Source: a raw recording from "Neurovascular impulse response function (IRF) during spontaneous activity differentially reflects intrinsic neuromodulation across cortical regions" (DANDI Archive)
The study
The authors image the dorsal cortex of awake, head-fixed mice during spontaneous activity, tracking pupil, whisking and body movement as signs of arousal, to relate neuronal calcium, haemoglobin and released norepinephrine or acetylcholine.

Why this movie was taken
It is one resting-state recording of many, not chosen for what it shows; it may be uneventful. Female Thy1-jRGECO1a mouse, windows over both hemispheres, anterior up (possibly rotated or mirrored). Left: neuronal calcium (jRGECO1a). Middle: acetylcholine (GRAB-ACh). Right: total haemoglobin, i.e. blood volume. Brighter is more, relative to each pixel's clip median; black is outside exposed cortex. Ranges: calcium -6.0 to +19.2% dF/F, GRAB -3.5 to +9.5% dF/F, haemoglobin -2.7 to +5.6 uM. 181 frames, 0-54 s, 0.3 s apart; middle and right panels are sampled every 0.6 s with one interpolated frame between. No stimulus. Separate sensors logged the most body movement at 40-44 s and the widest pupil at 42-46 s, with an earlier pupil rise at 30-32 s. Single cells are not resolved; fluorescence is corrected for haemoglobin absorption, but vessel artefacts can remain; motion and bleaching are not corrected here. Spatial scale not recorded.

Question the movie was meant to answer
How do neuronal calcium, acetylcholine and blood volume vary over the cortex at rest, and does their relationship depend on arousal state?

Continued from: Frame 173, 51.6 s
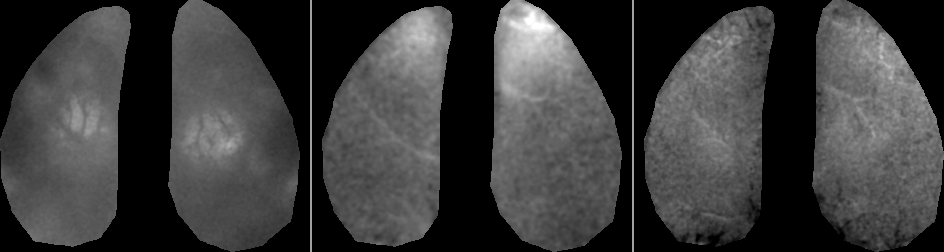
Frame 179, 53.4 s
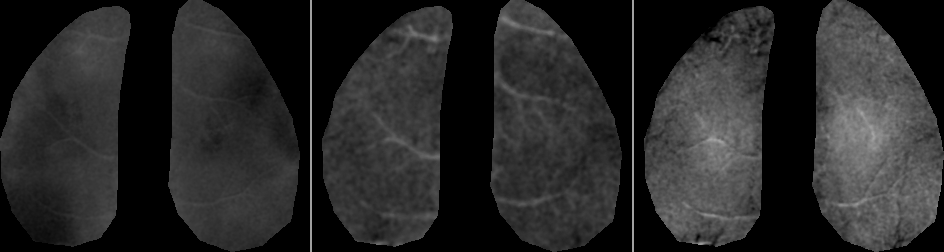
Both centres pulse again and then fall silent together, leaving blood volume raised above them. Calcium dims at 51.9 s and recovers at 52.2 s with posterior neurons active too. At 52.5 s one centre fires intensely while its partner is already weaker, before both collapse by 52.8 s. Firing then sinks further, with a posterolateral trough in one hemisphere by 53.4 s, probably as shared excitation gives way to a down state.

Branching vessels fill by 52.2 s, 0.6 s after the 51.6 s burst, within a broad rise in blood volume. A diffuse excess is left over both centres from 52.8 s and persists through silence, adding to what remained from the movement period. Its match to the firing sites supports local arteriolar dilation, here outside the main movement period.

Acetylcholine stays high frontally until 52.2 s, then falls until by 53.4 s medial frontal cortex is no higher than the cortex around it, consistent with brief release and clearance. Frontal blood volume falls over the same time in both hemispheres, so imperfect correction may exaggerate the decline, although its earlier rise came with little haemoglobin change; the remaining GRAB vessel lines probably are such error.

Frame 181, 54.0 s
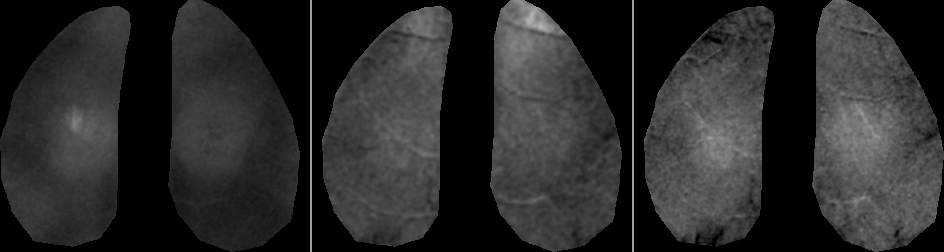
Cortex restarts its flank-to-centre cycle, unequally on the two sides, and acetylcholine is released with it. At 53.7 s neurons fire weakly along one lateral margin and frontally in that hemisphere, while a central trough and a dark flank remain in the other. By 54.0 s the flank has quietened and a compact central focus fires in the hemisphere whose flank led; its partner only recovers to its median, standing out because the surrounding cortex is low. Withdrawal of inhibition or shared input probably recruits them.

Acetylcholine rises across cortex by 54.0 s, most in medial frontal cortex of the hemisphere with weaker central firing, so local spiking alone does not set the pattern. Haemoglobin barely changes in that frontal tissue, which favours basal forebrain release; GRAB's frontal vessel lines turning dark is probably residual absorption or movement.

Blood volume stays raised over both centres, left from the 51.6–52.5 s bursts and the longer episode before; any response to this firing would come after the recording. Central coupling thus appears both at rest and during arousal, but one recording cannot establish how arousal changes it.

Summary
Cortical excitatory neurons, basal forebrain cholinergic axons and vessels interact here without a stimulus. Neurons repeatedly alternated between lateral flanks and a sharply bordered, mirrored central area, probably somatosensory (3.9, 6.0, 13.8, 19.5, 21.6, 51.6 s), with quiet periods between and brief mirrored posterior silences (21.3, 32.7, 34.2, 35.1, 46.8 s), probably down states. Acetylcholine rose in brief bursts, strongest in medial frontal cortex, usually while the centres fired; these probably reflect release followed by rapid clearance.

Stronger firing was followed about a second later by local blood filling, first clear at 22.8 s. Longer activity at 28.8–31.5 s overlapped the first logged pupil rise, with high acetylcholine and vessel filling. During movement, the centres stayed near the display ceiling from 40.8 to about 44 s; acetylcholine peaked at 42.6 s, and blood spread from the centres into larger vessels. Large veins darkened as both active episodes began. Firing collapsed between 45.6 and 46.2 s, as logged movement ended, but blood volume recovered only over several seconds. The usual cycling then resumed, adding central filling at 52.2–54.0 s.

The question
Partly answered. Calcium varied mainly as discrete, roughly mirrored patches, acetylcholine as broader, frontally weighted rises, and blood volume as delayed filling above the centres plus widespread, fast changes. Over the whole clip, central blood volume followed central calcium by about 0.9 s (correlation 0.86), and frontal acetylcholine moved with central calcium without measurable delay (0.83). Outside the two active episodes the vascular link was much weaker (about 0.4, at 0.6 s), whereas the acetylcholine link stayed moderate (0.62).

Does arousal change the relationship? Filling was larger, wider and longer in arousal, but one fixed delayed response with a gain of about 0.2–0.3 uM haemoglobin per % calcium described both active episodes, and the poorly constrained resting estimates (0.27 and 0.38) overlap it. Stronger, longer firing is therefore enough to explain the larger filling; a change in coupling is not shown. Acetylcholine did not rise with every central burst (15.6 s). Two arousal episodes, calcium at the ceiling, movement, possible bleaching and GRAB error limit the answer. Along vessels GRAB changed by about 0.7% per uM haemoglobin, so perhaps a third to a half of the central GRAB peak at 42.6 s could be vascular, but little of the frontal one.

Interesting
1. The central areas usually fired together but could fire almost alone (14.7, 26.7 s). This could mean shared thalamic drive or callosal coupling that is strong but not obligatory; in other mice spontaneous activity is highly bilateral in somatosensory cortex and probably partly callosal (PMC6510533). I am confident of the pattern, not the cause. Sensory mapping would identify the area; silencing one side or its callosal axons would test the coupling.

2. Large veins lost haemoglobin as the active episodes began (28.8, 40.2 s), vessels then filled over the centres and reached lateral trunks by 42.0 s, and a midline trunk filled by 45.0 s. Early venous loss at locomotion onset (PMC11931294) and retrograde arterial dilation (PMC7481125) are known from other work. I am confident of the order and moderately confident of the cause; posterior filling may be local, because posterior neurons fired too. Two-photon diameter imaging of identified vessels, with endothelial gap junctions disrupted, would test conduction.

3. Medial frontal acetylcholine rose with central firing even at rest (4.2, 9.6, 39.0, 51.6 s), and twice began first (3.6, 28.2 s), perhaps because basal forebrain bursts and cortical state changes share an input. In other mice cholinergic axons follow brief whisker and body movements as well as pupil size (PMC10238096), so small unlogged movements could be that link. I am fairly confident of release and unsure of the link. An acetylcholine-insensitive GRAB control, and cholinergic axon recording or silencing, would test both.

